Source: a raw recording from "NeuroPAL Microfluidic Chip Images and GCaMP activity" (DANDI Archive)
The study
Young adult C. elegans of NeuroPAL strain OH16230 carry a colour code that lets neurons be identified in a separate still image, and express the calcium indicator GCaMP6s in all neuronal nuclei. The collection asks how activity across identified neurons represents chemical stimuli.

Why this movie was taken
It is one worm (20191030_03) of many, not chosen for what it shows, so it may be uneventful. The head was imaged by spinning-disk confocal in a microfluidic chip. Grey round spots are nuclei, brighter when calcium rises; fine specks behind the brain are probably autofluorescent gut granules. Pulses: 2,3-pentanedione (odour) 19.8 to 29.8 s, 2-butanone (odour) 79.8 to 89.8 s, 160 mM NaCl (salt) 139.8 to 149.8 s. The clip is an excerpt, 0 to 179.2 s, 240 frames about 0.75 s apart (three volumes averaged). Pixels are 0.267 µm. It is a maximum projection of 21 planes 1.5 µm apart, so nuclei can overlap. Contrast is fixed (gamma 0.7); motion and bleaching are uncorrected; orientation may be rotated or mirrored. No colour code is shown, so neurons cannot be named.

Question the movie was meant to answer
Does the brightness of any head nuclei change, where and when, and is any change related to the chemical pulses?

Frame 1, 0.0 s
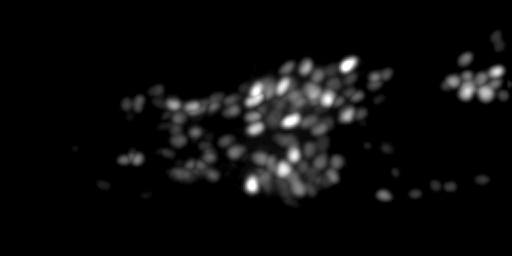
This is the head nervous system of a young adult *C. elegans*. Most of the worm's 302 neurons have their cell bodies in head ganglia packed around the pharynx and nerve ring, where their processes form synapses. Sensory endings at the nose detect chemicals and pass signals to interneurons, which integrate them and influence head and command motor circuits. These neurons mostly use graded potentials. Depolarisation opens voltage-gated calcium channels, and calcium reaching the nucleus brightens GCaMP6s there, so each spot gives a smoothed, seconds-scale readout of one neuron's activity.

Two attractive odours and then salt will test this pathway. In other work, AWC and AWA sense such odours and ASE senses salt. AWC is typically inhibited by odour and active on its removal, so responses may appear at either edge of a pulse.

Now, about 20 s before the first pulse, the brain is at baseline. The crowded ganglia surround a darker gap, probably neuropil or pharynx, with sparser nuclei probably extending toward the nose and a separate cluster farther back, perhaps the retrovesicular ganglion. A few nuclei far outshine their neighbours, suggesting high resting calcium or simply more reporter; one frame cannot separate these.

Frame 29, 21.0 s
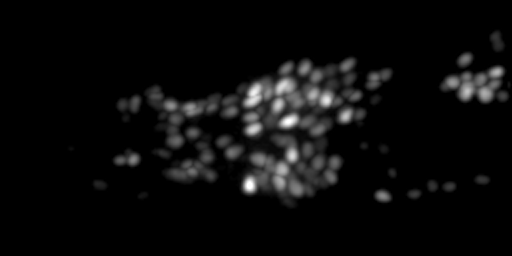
The brain answers the first odour within about a second, with a few neurons excited and others apparently inhibited. Three dim nuclei start to brighten together at about 20.3 s and are roughly two to four times brighter by 21.0 s, 1.2 s after 2,3-pentanedione began: two close together in the middle of the larger ganglion mass and one in the mass across the darker gap. Over the same second, a neuron at the outer edge of the larger mass and a bright central neuron across the gap each lose about a fifth to a third of their brightness. Most other nuclei hold steady, so this is probably calcium changing in a few neurons rather than movement. In other work AWA is excited by odour addition while calcium falls in AWC (PMC3426523, PMC4577979), so sensory cells of both signs are plausible, as are fast downstream interneurons. One onset cannot exclude coincidence, but five changes starting together make it less likely.

The baseline was not silent. The very bright nucleus at the rear edge of the larger mass fell to half by about 3 s, bottomed near 8 s, then rose again more weakly to a peak near 15 s, all before any odour. Its brightness was therefore largely calcium, and it fires spontaneously. The recording had already run for about 40 s before this excerpt, so a response to light onset is unlikely. Other bright nuclei persist, leaving their cause unresolved.

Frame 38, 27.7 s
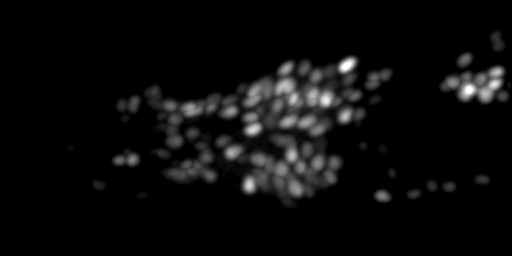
Activity is passing from one set of neurons to another while the odour is still present, on top of an adapting sensory response. Two of the three neurons excited at onset have lost about two thirds of their rise, and the third fades more slowly, as expected of cells that signal a concentration step. The central neuron across the gap that dimmed at onset falls to little more than half its pre-odour brightness by 24 s and stays there, as does the dimmed outer-edge neuron, which fits odour-driven suppression.

Separately, nuclei that were already bright before the odour lose calcium, mostly after 24 s: the one beside the dark gap, a forward pair in the larger mass and the very bright one across the gap. Steady neighbours argue against bleaching. The outer rear-edge neuron rises from about 22.5 s to a peak near 26–27 s. A broader group follows at 25 to 28 s, including several nuclei in the larger mass, one or two across the gap and at least two in the separate rear cluster.

Neurons this scattered, rising almost together, suggest a network state rather than direct sensory drive. In other work, immobilized worms alternate between forward and reverse motor-command states (PMC7014571), so this is probably such a switch, with motor neurons recruited if the rear cluster is the retrovesicular ganglion. Odour may have triggered it, but such switches also occur spontaneously. It precedes odour removal, so it is not an off response.

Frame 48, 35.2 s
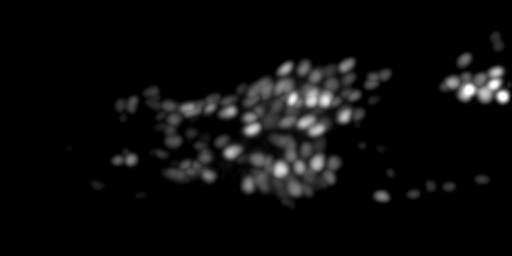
The network state entered during the odour outlasts it, which supports a self-sustaining brain state over direct sensory drive. Several nuclei in the larger mass stay high or climb through about 33 s, and one nucleus beside the dark gap is still brightening. In the rear cluster, the rearmost neuron rises steeply from 28.5 s, before the odour ends at 29.8 s, and remains bright, so removal did not start it; it probably joined the same motor-related state. The outer rear-edge neuron loses calcium, mostly between 30 and 33 s, while the state holds. It also flared at about 15 s without any switch, so it need not drive the transition.

Odour removal brings a second response from a neuron already excited at onset. In the middle of the larger mass, its nucleus had faded during the pulse, then nearly doubles in brightness by 30.0 s and is back to half that peak by 33 s. Responses at both edges suggest a cell, or two overlapping cells, sensitive to chemical change rather than to odour presence.

Across the gap, two nuclei dim and one is brighter by 30.0 s as part of the switch. The central neuron suppressed since odour onset stays low until about 32 s, then recovers to above its pre-odour level by 36 s. Suppression through the pulse with recovery about 3 s after it resembles an AWC-like cell, though AWC usually rebounds sooner, so downstream release from inhibition is also possible.

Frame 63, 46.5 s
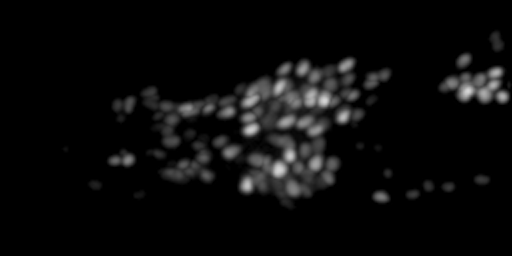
The network is leaving the state it entered during the odour, and sets of neurons swap activity within a few seconds. The first sign is in the rear cluster, where the rearmost neuron loses calcium between 35.2 and 39 s and its bright neighbours follow, mostly after 40.5 s. In the larger mass, the brightest central neuron stays high to 40.5 s, then collapses between 42.7 and 45 s, while others fade more gradually.

Other neurons rise as these fall. Across the gap, one nucleus brightens from 42.7 s while its neighbour dims, and several in the forward and middle larger mass climb by 46.5 s. Such opposed changes argue against bleaching and fit a switch between antagonistic motor-command states. The outer rear-edge neuron rises again and peaks at about 45.7 s, its fourth event after those near 0, 15 and 27 s. The wait of about 19 s while the opposing state held was the longest so far, so the state may slow its firing without controlling it outright.

No chemical changed here, about 15 s after odour removal, so the switch is probably internally generated, which makes coincidence more plausible for the earlier one.

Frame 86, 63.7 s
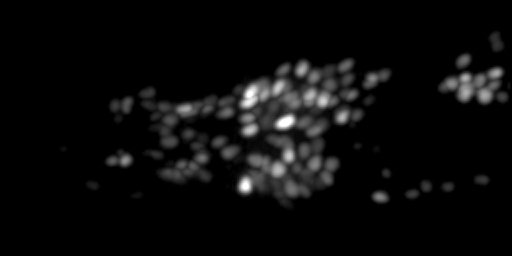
The network completes its switch and settles into the opposite state, now held for over 10 s with no chemical change. A neuron beside the dark gap gains calcium steeply between 46.5 and 52.5 s and stays high, as do a forward pair in the larger mass and the front-edge neuron across the gap. Display saturation may hide finer changes at the brightest peaks. The gap neuron's rearward neighbour and the rearmost neuron of the rear cluster fall by about 52.5 s, again arguing against a global artefact, and one dim neuron within the rear cluster begins to gain calcium instead.

A fast rise followed by a plateau fits sustained depolarisation, probably maintained by recurrent synapses and gap junctions, with the opposing set inhibited. Whether this is the forward or reverse command state cannot be told without identities.

The outer rear-edge neuron dims by 49.5–52.5 s, flares again at about 57 s and fades, while the state holds, so it fires intermittently within a state. A neuron across the gap flares with it at about 56 s, as it also did near 15 s, so the two may share input. The neuron that answered both odour edges stays near baseline apart from a small bump at 60 s, which shows that its activity is rarely spontaneous.

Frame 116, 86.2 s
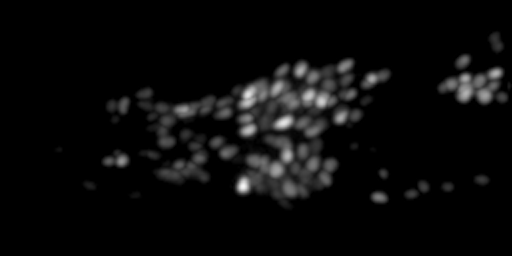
The network keeps the state it entered at about 50 s, and 2-butanone, present since 79.8 s, has not visibly switched it. The neuron beside the dark gap loses calcium slowly, as does the forward pair more weakly. This probably reflects adaptation or weakening recurrent drive, although bleaching could contribute. The rear cluster is mostly steady, but one of its neurons gains calcium in two waves peaking near 66 and 78 s, both before the odour, and is declining again by 86.2 s.

Two neurons at the outer edge of the larger mass fire on top of this state. One is high at 71–74 s and subsides by 78.7 s, entirely before the odour. The rear-edge neuron peaks at about 70.5 s, falls by 75 s and peaks again at about 83 s. That second rise follows odour onset, but its similar earlier flares make coincidence likely and support intermittent firing.

Butanone onset excites no group of dim neurons as 2,3-pentanedione did. The cell that answered both pentanedione edges stays flat through the pulse so far, so switching the flow is not enough to excite it. A neuron just behind the larger mass steps up at 79–80 s, but it had been climbing since about 50 s and may have started before the odour. Weak responses, or inhibition of an already dim cell, would be hard to see.

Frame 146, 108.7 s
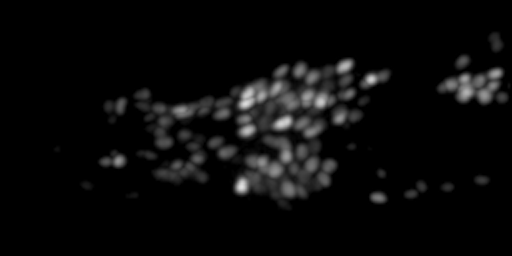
Removal of 2-butanone is followed by a strong sensory-like response and then a brief departure from the long-held state. The neuron in the middle of the larger mass that answered both edges of 2,3-pentanedione, silent through the butanone pulse, begins to rise at about 92.3 s, peaks at nearly five times baseline at 93.0 s, about 3 s after removal, and is near baseline by 97.5 s. A small neuron across the gap also flares at 91.5–93 s. In other work AWC, ASE and AWB can all be active on odour removal (PMC4577979), and the same nucleus responding to a second odour makes coincidence less likely, although one of two overlapping cells or a downstream cell could be responsible.

The exchange follows: by about 95 s the neuron beside the dark gap, the forward pair and the front-edge neuron across the gap are losing calcium, while the gap neuron's two rearward neighbours, a central neuron, cells across the gap and at least two rear-cluster neurons gain it, peaking near 99 s. The rearmost neuron of the rear cluster does not join this time. By 102–108.7 s the pattern largely reverses. Such a transient exchange probably reflects a short bout of the opposing motor-command state, perhaps prompted by odour removal, though the switch at 42–50 s needed no chemical change.

The gap neuron's recovery argues against bleaching as the main cause of its dimming. The outer rear-edge neuron peaks at about 95 s as this bout begins, in its largest flare since 27 s, the previous entry into that state; it rises again by 108.7 s as the original state returns.

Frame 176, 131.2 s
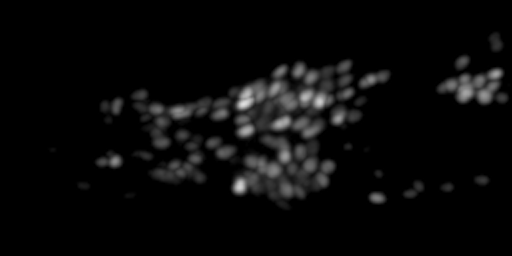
The network holds the state it returned to, with no chemical present. The neuron beside the dark gap, the forward pair and the bright cell across the gap stay active, and the rear cluster changes little. The gap neuron again fades slowly, probably through adaptation or weakening drive, with bleaching a possible contributor. A neuron just behind the larger mass also loses calcium from about 110 to 131.2 s, with a partial rebound near 122 s, while a neuron toward the nose roughly doubles its brightness by about 125 s and then begins to fall. Both look like spontaneous activity within the state.

Against this plateau, the outer rear-edge neuron peaks at about 111 and 124 s and is low by 118 and 131.2 s. Counting from the start, it has now flared about every 11–19 s, typically 13 s, through both network states, suggesting a slow intrinsic or circuit rhythm rather than a marker of transitions. One neuron across the gap flares with it at about 110 and 124 s, as at 15, 56, 71 and 94 s, so the two are probably coupled or share input. In other work SMD head motor neurons keep firing rhythmically in immobilized worms (PMC7014571), which makes a head motor oscillator plausible. Such a rhythm could coincide with the coming salt pulse without being caused by it.

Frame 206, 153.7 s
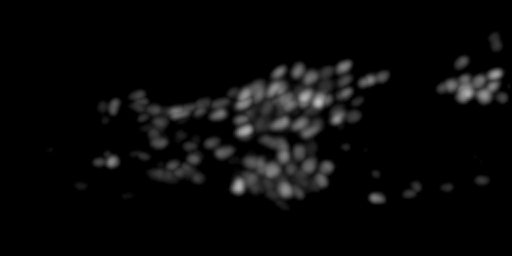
Salt excites the same neuron in the middle of the larger mass that answered 2,3-pentanedione onset and both odour removals. It is dim at 139.5 s, rises from 140.3–141 s to more than three times baseline at 142.5 s, fades while salt is still present, and then rises a second time to a smaller peak at 150.8 s, about 1 s after removal. It has now responded at five of six chemical edges, with only a small bump elsewhere, so coincidence is unlikely. In other work ASEL responds to rising and ASER to falling NaCl (PMC8429449), but one nucleus responding to odours and to both salt edges fits a broadly tuned sensory or downstream cell better, or two neurons overlapping in depth. A neuron across the gap also climbs from about 141 s, gains more than half its brightness by 145 s and stays raised past salt removal, a slower candidate salt response.

The network state does not fully switch. From about 149 s, close to salt removal, the neuron beside the dark gap loses about 30% of its calcium within 3–4 s and the forward pair dims, while a neuron in the rear cluster and the gap neuron's rearward neighbour rise slightly at 151–153 s. This resembles a weak, partial version of the exchange that followed 2-butanone removal.

The outer rear-edge neuron peaks at about 138 s, before salt, and again at about 150 s after starting to rise near 146 s. Both fit its rhythm, so salt probably caused neither.

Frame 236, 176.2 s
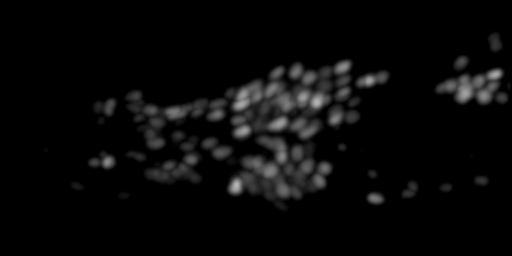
The network stays in the same state to near the end of the excerpt, with no full switch in the 26 s after salt removal. The rear cluster is nearly steady and the front-edge neuron across the gap remains bright. The neuron beside the dark gap, which fell around salt removal, regains about a third of its brightness by 165–173 s, and one of the forward pair also rises to a peak near 173 s. Such recovery means that the earlier fall was not simply bleaching and fits a partial departure from the state followed by return. Across the gap, the neuron that stayed raised through the salt pulse loses calcium and is at its pre-salt level by about 159 s, which fits a slow response to salt, although drift within the state is possible.

The outer rear-edge neuron dims by 157.5 s, flares at 165.0 s, is low by 168.7 s and rises again at 176.2 s. Its rhythm therefore persists without stimulation, supporting an internal origin. A small neuron just behind the larger mass also brightens at 176.2 s, too late for a simple salt-off response.

Overall, internally generated activity dominates this recording. Each chemical was given once, but one neuron's repeated responses at pulse edges give good evidence of a chemical signal reaching this brain.

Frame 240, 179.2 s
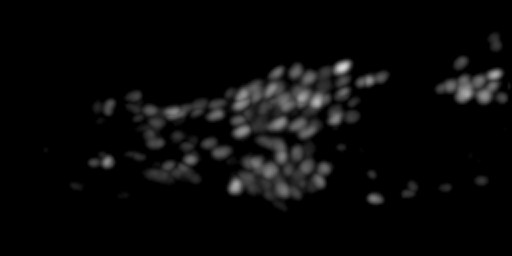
The excerpt ends with the outer rear-edge neuron in another calcium rise while the rest of the network holds its state. Its nucleus brightens step by step from 176.2 to 179.2 s and is now the brightest in the larger mass, about 14 s after its 165.0 s flare and nearly 30 s after salt ended. Its close neighbours stay flat, so calcium is probably entering this one cell rather than the tissue shifting, and the interval again fits its internal rhythm. The peak may not yet be reached.

The small neuron just behind the larger mass fades between about 177 and 179.2 s, so its brightening was a brief event that did not spread. The neuron beside the dark gap dims slightly, while the rear cluster and most cells across the gap barely change.

Over the whole recording, several head neurons changed calcium, mostly through state switches and this rhythm. The best chemical candidate is the neuron in the middle of the larger mass that rose at the onset and removal of 2,3-pentanedione, the removal of 2-butanone and both edges of salt; repeated pulses would be needed to confirm it and name the chemical feature it reports.

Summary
Sensory neurons at the nose pass chemical information to interneurons and motor circuits in the head ganglia, and nuclear GCaMP6s gives a slow readout of each neuron's calcium. Here, internal activity dominated. The first and later frames share an active set: the neuron beside the dark gap, a forward pair and the front-edge neuron across the gap. At about 20.3 s, as 2,3-pentanedione arrived, three dim neurons brightened and two others dimmed. By 25.5–35.2 s an opposing set was active, including the rearmost cell of the rear cluster. The network switched back at about 42–52 s without a chemical change, left this state briefly around 95–102 s after 2-butanone, and then held it apart from a weak, partial exchange around salt removal. One neuron in the middle of the larger mass rose at five of the six pulse edges. The outer rear-edge neuron fired rhythmically throughout, and its bright start was probably the end of one such flare.

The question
Yes, several head nuclei clearly changed brightness, in both ganglion masses and the rear cluster; neighbours moving in opposite directions exclude bleaching or focus as the sole cause. Some changes are probably chemical responses. The strongest candidate is one nucleus in the middle of the larger mass: it rose at pentanedione onset (20.3 s) and removal (30.0 s), butanone removal (peak 93.0 s), salt onset (peak 142.5 s) and, weakly, salt removal (150.8 s), with only a small bump at 60 s otherwise. It ignored butanone onset, so it does not merely report flow switching; two overlapping cells are possible. Two other neurons rose only at pentanedione onset. A bright neuron across the gap was suppressed from pentanedione onset until about 3 s after removal, and another there was raised from about 141 to 155 s, around salt. No clear response to butanone onset was seen. Each chemical was given once and neurons are unnamed, so tuning and identity remain open. The state switches are not clearly chemical: one here occurred between pulses, and two other worms of the collection also switched before or between pulses.

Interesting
The outer rear-edge neuron flared about every 11–19 s, typically 13 s, from the start to the end, across state changes and chemicals, and a neuron across the gap usually flared with it. The repetition is clear, but its origin is not; a head motor oscillator is plausible, since SMD neurons fire rhythmically in immobilized worms (PMC7014571). Identify both by NeuroPAL colours, then record without stimuli and in synaptic-release mutants.

The network returned to nearly the same active set after two departures, suggesting recurring opposed states. I am fairly confident of the pattern, less so that it represents motor commands. The first departure began during an odour and the second just after odour removal, so chemical edges may nudge the switch. Identify the cells, repeat pulses at random times and silence a command neuron such as AVA.

The head gradually lengthened: nuclei near the nose moved forward by about 7–8 µm, while the rear cluster moved less than 1 µm. The displacement is clear; its cause could be muscle relaxation, as under a paralytic, or slow mechanical creep in the chip. Track nuclei while imaging muscle calcium, varying the paralytic and chip pressure.

